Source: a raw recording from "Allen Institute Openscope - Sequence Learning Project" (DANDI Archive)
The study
Head-fixed mice passively watch three 2 s natural movie clips (A, B, C) while multi-plane two-photon imaging records four visual cortical areas at two depths each. It asks whether neurons come to predict a trained A-B-C sequence, and whether several areas do so.

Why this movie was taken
It is one of many recordings, not selected for its content; random-order sessions before and after training allow comparison. This mouse (690567, male, 148 days, Cux2-CreERT2;Camk2a-tTA;Ai93) had 3 earlier training sessions on record. GCaMP6f in upper-layer excitatory neurons brightens when a cell fires. Anteromedial visual cortex, 183 µm deep, 4 min into the session. Left: fluorescence, fixed contrast. Right: dF/F against each pixel's median in this clip, 0% black to +66% white; steady brightness is removed and flickering speckle is noise. 142 frames, about 0.42 s apart, 0 to 59.32 s; 4 raw frames averaged, so fast timing is blurred. Single plane, 1.21 µm pixels, motion-corrected, smoothed. Onsets (s): grey 0.8, 14.8, 16.8, 28.8, 36.8, 52.8; A 6.8, 20.8, 22.8, 40.8, 42.8, 48.8, 56.8, 58.8; B -1.2, 4.8, 12.8, 18.8, 24.8, 26.8, 30.8, 54.8; C 2.8, 8.8, 10.8, 32.8, 34.8, 38.8, 44.8, 46.8, 50.8. Recorded running speed 0 throughout.

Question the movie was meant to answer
Which cells, if any, change brightness, when, and does this relate to the clips or grey screen?

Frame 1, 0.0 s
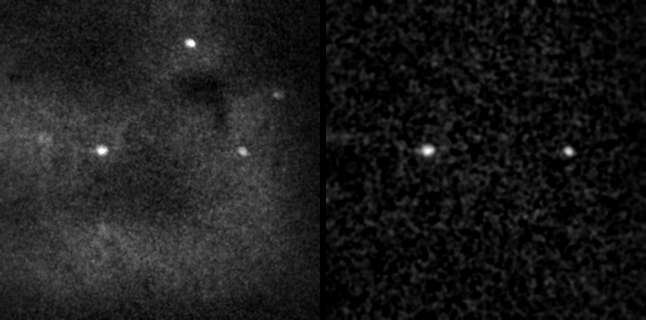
The upper-layer excitatory neurons of anteromedial visual cortex, a higher visual area, carry GCaMP6f here. When one of these cells fires, calcium enters through voltage-gated channels, binds the sensor and brightens the soma, then is pumped out, so in other work a burst leaves a glow that fades over roughly a second. In mouse cortex such neurons usually fire sparsely, driven by input from primary visual cortex and thalamus and held in check by local inhibition. The experiment asks whether clips A, B and C, or the grey screen, recruit particular cells, and whether training has left them anticipating the sequence.

Clip B has been on for 1.2 s, and two well-separated neurons are above their own baselines, the left one more strongly, while the rest of the population shows nothing above noise. A third soma, near the dark patch that is probably a blood vessel's shadow, is bright in raw fluorescence yet absent from dF/F, so it is at its usual level: perhaps high resting calcium, heavy expression or a filled, unhealthy cell. The two active cells may be responding to B, but their rise came before the movie began, so spontaneous firing or an earlier trigger is equally possible. The mouse is stationary, so running does not explain it.

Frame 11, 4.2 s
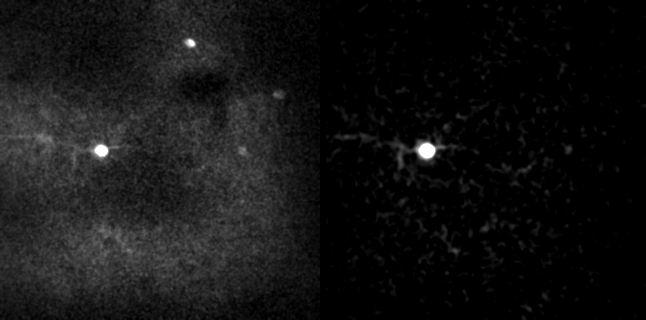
The strong left neuron fires in three surges, the last the strongest. It brightens through late clip B and at 0.4 s calcium already lights thin processes around it, including a long leftward one with a side branch. It declines through grey, rises again at 2.9 s and peaks from 4.2 s, lighting the same processes. These are probably its dendrites, where back-propagating spikes open calcium channels; dendritic spikes could add to this. The larger soma is mostly display saturation, not swelling.

Other cells fire briefly and at different times. The right neuron fades through grey and is weak by 2.1 s. An upper-left neuron flashes at 0.8 s, just as B ends, and is dark by 1.3 s. A far-left neuron is active from 1.7 to 2.9 s, starting about 0.9 s into grey and so before C. C may drive the left cell's last surge, but it is already bright at 2.9 s, only about 0.1 s into the clip, so late-grey, spontaneous or anticipatory firing remains possible. Repeats must decide.

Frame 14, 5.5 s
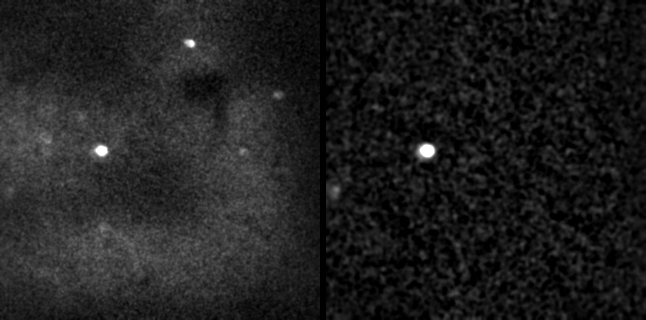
The strong left neuron is coming down from its peak, and its dendrites lose signal before the soma. The long process and side branch shrink to stubs by 4.6 s and are gone by 5.0 s, while the soma still saturates the display at 5.5 s, though its glow has contracted. Thin dendrites have much membrane for little volume, so they probably clear calcium faster; their weaker signal also reaches noise sooner. The soma may be emptying a large calcium load or still firing. Since its glow spans late C and the first 0.7 s of B, it cannot be assigned to either clip.

Others brighten faintly after B onset (4.8 s): the far-left neuron and a small neighbour between it and the strong cell, both active at 2.5 s in grey, flicker at 5.0 s, so they are not tied to grey alone. A probable soma at the far left edge follows at 5.5 s. A weak field-wide rise at 5.5 s adds as much signal in the vessel shadow as in bright tissue, so it is probably light from the stimulus screen rather than neuropil activity.

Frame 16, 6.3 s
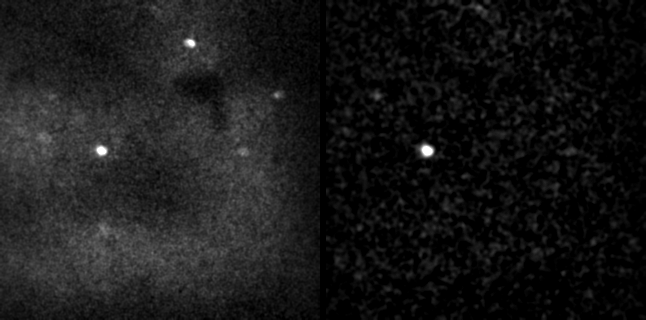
The strong left neuron keeps clearing calcium through clip B, with no sign of a new burst. Its glow contracts steadily, yet the soma still saturates the display at 6.3 s, about 2 s after its peak. That is slow for GCaMP6f after a brief burst in other work, so the cell probably took on a very large calcium load or is still firing at a falling rate. Clip B has not visibly re-excited it, although a small response could hide under the saturated signal.

The probable soma at the far left edge is back at baseline by 5.9 s. A faint patch appears up and left of the strong cell at 6.3 s, 1.5 s into B, where the upper-left neuron flashed at the end of the first B; it may be starting to fire again.

The field-wide rise has reversed by the same amount in the vessel shadow as in the surrounding tissue, which fits changing screen light rather than neuropil activity or a depth shift.

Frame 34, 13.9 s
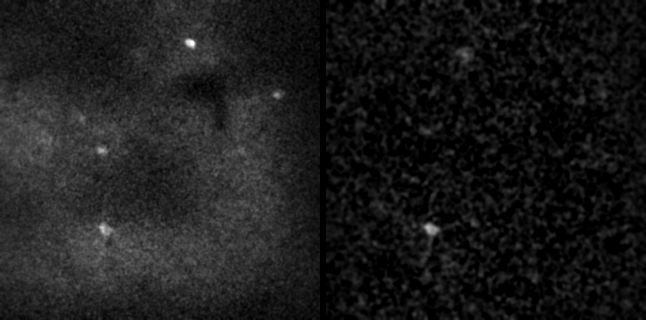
The upper-left neuron bursts at the end of clip B while the strong left cell finishes clearing its calcium. It reaches about 75% above baseline at 6.7 s, 1.9 s into B, and is dark by 7.6 s. It also flashed as the first B ended, so a late scene in B becomes a candidate driver. A bottom neuron then fires at 7.2 s, 0.4 s into A.

The strong left soma drops below display saturation by 7.6 s and is nearly at baseline by 10.1 s. A smooth decline through clip A suggests a large load being pumped out, though tapering firing could prolong it. Two further C clips leave it dark, which weakens C as a reliable driver.

A separate neuron just above it brightens in both C clips, at 9.7 s (0.9 s in) and 11.4 s (0.6 s in), and is dark by 12.6 s, so it may respond to C. A lower neuron, faint before, is bright at 13.9 s, 1.1 s into B, with a downward process that is probably a dendrite. A diffuse patch near the top may be an out-of-focus soma.

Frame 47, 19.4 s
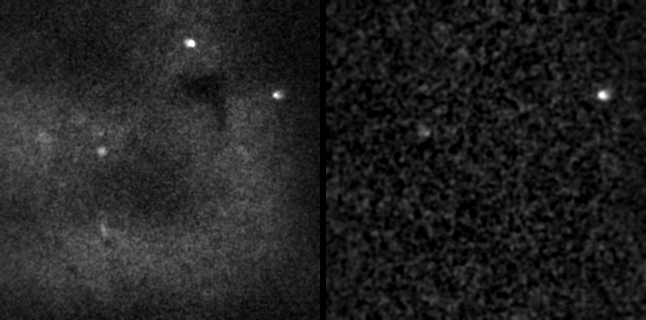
The upper-left neuron fires late in clip B for the third B in a row. It rises at 14.3 s, 1.5 s into B and so before the clip ends, peaks at 14.7 s and is dark by 15.6 s. One-second responses to other stimuli are absent so far, so a scene late in B is now a serious candidate driver. The lower neuron is near baseline by 14.7 s, much faster than the strong left cell cleared, so it probably took on a smaller calcium load.

After an apparently quiet spell, the far-left neuron and its small neighbour glow together at 17.7 s, 0.9 s into the second grey period, as they did in the first grey; the grey just before gave nothing.

A different neuron, at the upper right and not the right neuron seen at the start, flares next. It is weakly up at 18.5 s, 0.3 s before B, and near its peak at 18.9 s, only about 0.1 s into B, so its burst probably began in late grey. The bright soma near the vessel also rises faintly at 18.5 s, so it may be a live cell, if this is not movement.

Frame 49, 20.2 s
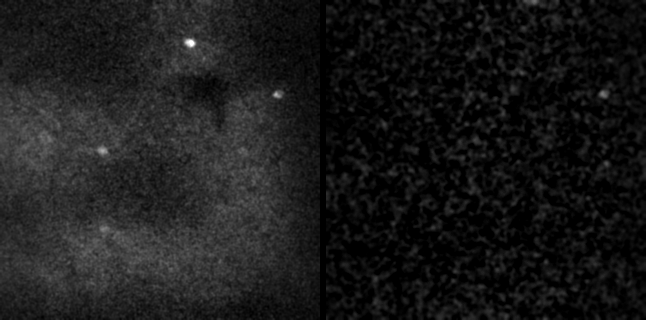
The upper-right neuron has ended its burst and clears calcium while clip B is still playing. Its soma is already past its peak at 19.4 s, falls to a weak glow by 19.8 s and stays weak at 20.2 s, 1.4 s into the clip. The signal decays with a time constant of about 0.9 s, roughly half that of the strong left cell, which fits a shorter burst and a more modest calcium load. The faint glow that remains could be the tail of clearance or a few further spikes.

If B drove this neuron, it answered only the first moments of the clip, and the rise just before onset argues against even that. It was silent in the three earlier B clips, so late-grey, spontaneous or anticipatory firing is at least as likely. The right neuron that was active at the start shows nothing here.

The faint patch above the strong left cell is gone by 19.8 s, too brief and weak to count as confirmed firing. No other soma clearly joins in.

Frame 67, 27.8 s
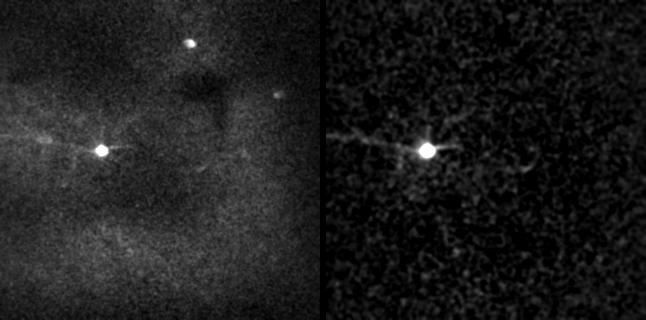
Two events stand out: the upper-left neuron fires late in B again, then the strong left neuron starts a second large burst. The upper-left cell peaks at 20.6 s, 1.8 s into B, its fourth late-B burst in four B clips; yet it is silent at the end of the next B (24.8 s), so the response can fail. That B is also the only one so far to follow A.

The strong left neuron is at baseline at 26.9 s, rising at 27.3 s and saturating at 27.8 s, 1.0 s into a second successive B. Its leftward, upward and rightward processes light again, probably through back-propagating spikes. A curved process farther right lights too, as it did at 0.4 and 4.2 s, so it probably belongs to this cell. It was quiet in three earlier B clips, so intermittent bursting fits better than B tuning.

In between, the bottom neuron fires at 21.0 s, again just as A follows B, and a ring-like lower central cell fires 0.7 s into A. The neuron above the strong cell fires in the second A (24.4 s), arguing against selectivity for C. At 25.7 s the far-left neuron gives its strongest event yet, 0.9 s into B, with its small neighbour, so it is not selective for grey.

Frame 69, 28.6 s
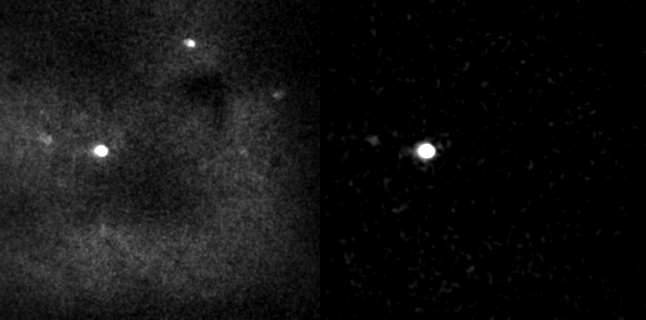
The strong left neuron keeps its large somatic calcium load to the end of clip B, while its dendrites lose their signal first, as after its earlier surges. The soma's glow is broader at 28.2 s, so calcium was still entering. By then the upward process has faded, but the leftward and rightward ones persist. By 28.6 s almost all are gone, while the soma still saturates the display.

Faster dendritic clearance fits well. The field is dimmer at 28.6 s, but equally so everywhere and as at other clip ends, so this is probably screen light and does not explain the loss. A weak patch remains along the former leftward path, perhaps a thicker dendritic segment or another soma.

The curved process farther right is dark by 28.2 s, before the main dendrites. Since it has lit with this cell each time, it is more likely a thin distal branch that clears or reaches noise sooner than a separate neuron.

The upper-left neuron stays silent as this B ends, its second failure in a row. Grey has not started, so it cannot explain these changes.

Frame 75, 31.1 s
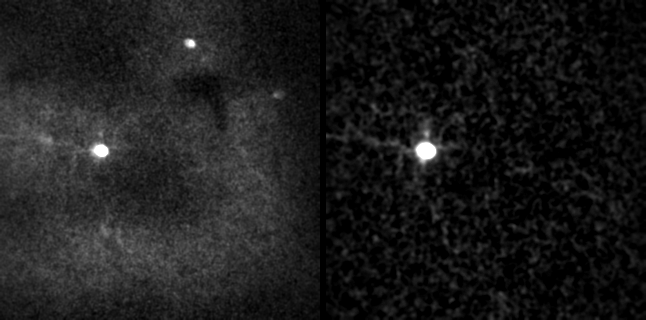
The strong left neuron spends grey clearing calcium, then bursts again before that load is gone. Its glow shrinks from 28.6 to 29.9 s with no sign that grey onset (28.8 s) excites it. The soma turns upward slightly at 30.3 s and has jumped by 30.7 s, when the leftward, downward-branching and rightward dendrites glow again; it is larger still at 31.1 s, with the curved rightward process faintly lit. The same branches lighting each time fits spikes repeatedly invading the dendritic tree.

Most of the rise is present at 30.7 s, about 0.1 s before B onset (30.8 s), too early for a cortical response to that clip. This burst therefore probably began in late grey. The cell stayed quiet at the grey-to-B change at 18.8 s, and its earlier surges also came in clusters about 3 s apart, so intrinsic or network-driven bursting remains likely.

The small patch just above it appears faintly at 29.9 s and clearly at 30.3 s, before the other dendrites. It is probably the neighbouring neuron, now active in grey as well as in all three clips, though a local event in an upward dendrite is possible. The far-left neuron is only marginally above baseline 1.1 s into this grey.

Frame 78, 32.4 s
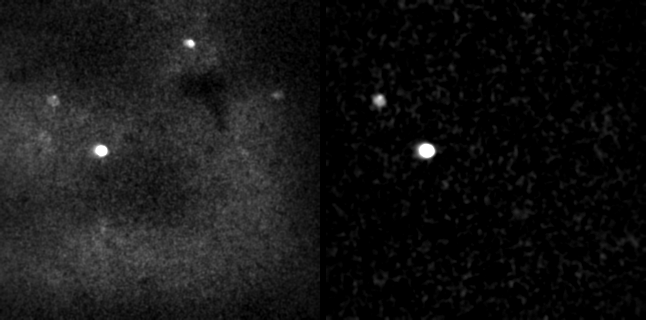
The upper-left neuron fires abruptly late in clip B again, while the strong left cell clears its latest calcium load. The upper-left soma is at baseline at 32.0 s and about 50% above it at 32.4 s, 1.6 s into B, in raw fluorescence as well as dF/F. It is the same cell that fired late in the B clips ending at 0.8, 6.8, 14.8 and 20.8 s, and at the same moment. It failed in the two back-to-back B clips at 24.8 and 26.8 s. The rise begins before B ends, so a late scene in B, rather than the clip's offset, probably drives it. In other work, visual cortex neurons answer natural movies with precisely timed but unreliable spiking episodes [PMC8397750].

The strong left neuron's long dendrites are gone by 32.0 s, and its saturated glow contracts steadily, with no new burst visible as B continues. The small patch just above persists at 31.6 s and is nearly gone by 32.0 s. Outlasting the long dendrites mildly favours a separate neuron, though a thicker proximal dendrite could also clear more slowly.

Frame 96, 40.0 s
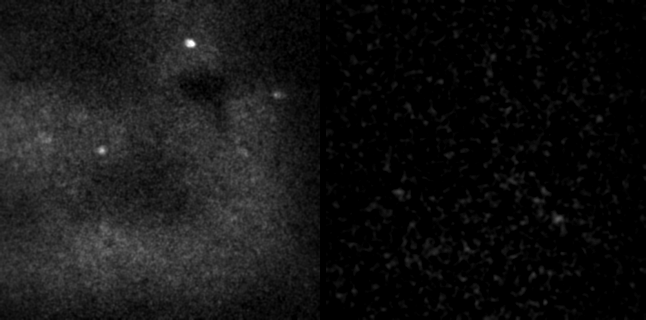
The strong left neuron spends this interval clearing calcium, with no new burst visible through the rest of B, two C clips and a grey screen. Its soma leaves display saturation near 35 s, is faint at 37.4 s and near baseline by 38.7 s. The decay has a time constant of about 2 s, close to the 1.7 s after its first cluster, although other clips were playing. This favours removal of a large load over stimulus-sustained firing. It also stays dark 1.2 s into another C.

The upper-left neuron peaks at 32.8 s, exactly as B gives way to C, and is back to a trace by 33.7 s, with a time constant near 0.4 s, as expected for a short burst.

A small group then brightens together at 35.3 s, 0.5 s into C: the neuron above the strong cell, two right-hand somata, and a lower-left soma that is dim, beside another that peaks at 35.8 s. The group suggests shared input, but the C before it (32.8 s) gave nothing similar. A bottom-left soma is weak at 36.2 s, and in grey (37.4 s) the far-left neuron glows again, with a second bottom-left soma. Grey has now lit the far-left cell repeatedly, though it also fired strongly in B.

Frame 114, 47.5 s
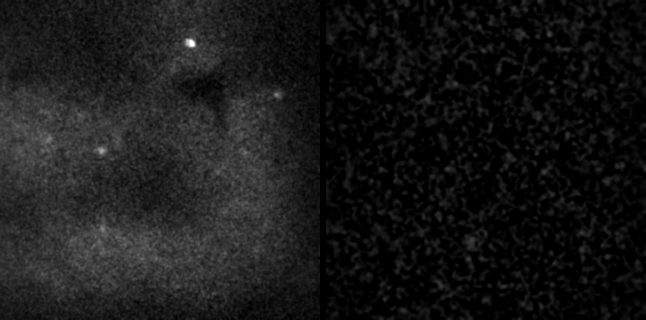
The population stays in a sparse, weakly active state through the end of C, two A clips and two more C clips, and the strong left neuron shows no new burst. Its silence in clips that sometimes accompanied activity before again favours intermittent bursting over reliable clip tuning. The upper-left neuron is also silent here, and no B clip is shown, as a late-B response would predict.

A lower-left neuron fires most clearly at 41.2 s, 0.4 s into the first A, and is visible in raw fluorescence too. It is already up at the A onset and was weakly active during C at 35.3 s, so A is not its only context. It has nearly cleared by 42.5 s. The lower central neuron that fired in A at 21.5 s glows weakly at 42.1 s, 1.3 s into this A, then returns to baseline; A is a weak candidate driver.

Field-wide rises at 45.0 and 47.5 s both fall early in C, as they do in every C clip, and are equally large in the vessel shadow and in bright tissue. They are probably screen light reaching the detector, not neuropil firing or tissue movement.

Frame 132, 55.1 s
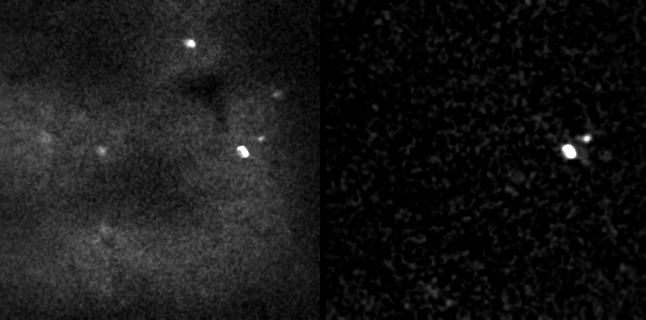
The right neuron fires its strongest burst yet, starting before clip B. It is at baseline at 53.9 s, about 30% up at 54.3 s, half a second before B onset, near its peak at 54.7 s, and saturated at 55.1 s. B (54.8 s) therefore cannot have started it. A compact spot beside it, perhaps a dendrite or a neighbouring cell, rises at the same time and is already fading at 55.1 s. The right neuron was last active at the very start of the movie and has been silent in every B clip since, so B tuning is not supported. The burst began in late grey, when the upper-right neuron (18.5 s) and the strong left one (30.3–30.7 s) also began bursts; late-grey excitation, anticipation of the next clip or coincidence could explain this.

Before that, a small central patch glows in A (50.1 s), and the lower central and two bottom-left somata fire together late in C (52.6 s), then clear by 53.9 s. The far-left neuron glows 1.0 s into grey, as in most earlier grey periods, and another bottom-left soma fires at 54.3 s. The strong left neuron stays quiet.

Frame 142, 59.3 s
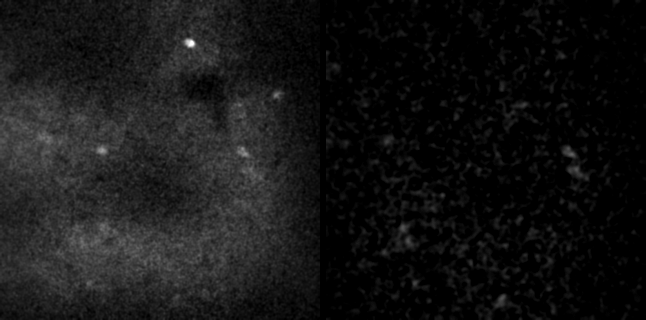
The right neuron clears its calcium smoothly over about 4 s, through the rest of B and into A, with a time constant near 2 s and no sign that A onset (56.8 s) re-excites its soma. The compact spot beside it is gone by 56.0 s while the soma still saturates, which fits either a dendrite or a neighbour that fired briefly. By 59.3 s the soma is faint, and a weak patch just below it could be another process or cell.

The upper-left neuron fires late in B once more: it rises at 56.4 s, 1.6 s into the clip, peaks above 80% at 56.8 s and is fading at 57.2 s. It has now done so in six of eight B clips and at no other time, so a response to a late scene in B is well supported in this minute. The bottom neuron fires 0.4 s into A, its third event; all three came as A followed B, and other A clips gave no clear response. Another soma near the bottom edge glows weakly 0.5 s into the next A.

Over the minute, sparse, irregular firing dominates, with one convincing clip-locked cell. Far-left firing in grey remains a weaker candidate; nothing here demonstrates sequence prediction.

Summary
Upper-layer excitatory neurons in this higher visual area fire sparsely, and GCaMP6f reports each burst as a somatic calcium rise that fades as calcium is cleared. One upper-left neuron fires late in clip B again and again (0.8, 6.7, 14.7, 20.6, 32.8, 56.8 s). The strong left neuron instead fires in two clusters, at 0.4–4.6 s and 27.3–31.1 s. Each of its larger bursts lights the same long processes, probably because spikes invade its dendrites. Those processes dim within about a second, while the soma decays with a time constant of roughly 1.5–2 s and needs 6–7 s to reach baseline. It stayed quiet after 38.7 s.

The right neuron was active at 0.0 s and burst once more, from 54.3 s. A different, upper-right neuron burst at 18.9 s. Others flashed alone or in small groups (23.6, 25.7, 35.3, 52.6 s). Field-wide changes repeat with each clip and are equally large in bright tissue and in the vessel shadow, so they are probably light from the stimulus screen, not neuropil activity.

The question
Individual cells clearly change brightness, and one relates to a clip. The upper-left neuron fired at the end of six of eight B clips and in no other clip or grey period. It began 1.5–1.8 s into B, before the clip ended, whether grey, A or C came next, so a late scene in B probably drives it. It failed in the two back-to-back B clips (24.8, 26.8 s). A bottom neuron fired just after A onset at 7.2, 21.0 and 57.2 s, the three times A followed B, but not clearly in other A clips. The far-left neuron glowed in most grey periods (2.5, 18.1, 37.4, 53.8 s; weakly at 29.9 s), yet its largest event was in B (25.7 s). The strong left, right and upper-right neurons follow no clip. This irregular order cannot demonstrate A-B-C prediction, and running does not explain the activity.

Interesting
1. The late-B neuron is precise in time but not fully reliable. In other work visual cortex neurons answer natural movies with precisely timed but stochastic spiking episodes [PMC8397750], and GCaMP6f in this mouse line misses many single spikes [PMC8060029]. I am fairly sure of the late-B link. The only B known to follow A, the trained order, gave no response; suppression of an expected clip is a guess from one case. Many A-B and non-A-B trials would test it.

2. Calcium clears at very different speeds: a time constant near 0.4 s in the upper-left neuron, 0.9 s in the upper-right, but 1.5–2 s in the strong left and right cells. The sensor alone is therefore not the limit; larger loads, stronger buffering or tapering spikes could be. The difference is clear, its cause is not. Simultaneous patch recording would separate them.

3. Three different cells began bursts around the end of grey, just before or at the next clip: upper-right (18.5 s), strong left (30.3–30.7 s) and right (54.3 s); the strong left also rose at 2.9 s. Regular 2 s timing would let the brain expect a change, but chance or slow network state fits too. I am unsure. Grey periods of varied length, with pupil tracking, would test it.

4. The bright soma near the vessel stays bright with almost no dF/F change. It could be over-expressing, calcium-loaded or simply silent; a faint rise at 18.5 s may be movement. Checking for a sensor-filled nucleus would help.

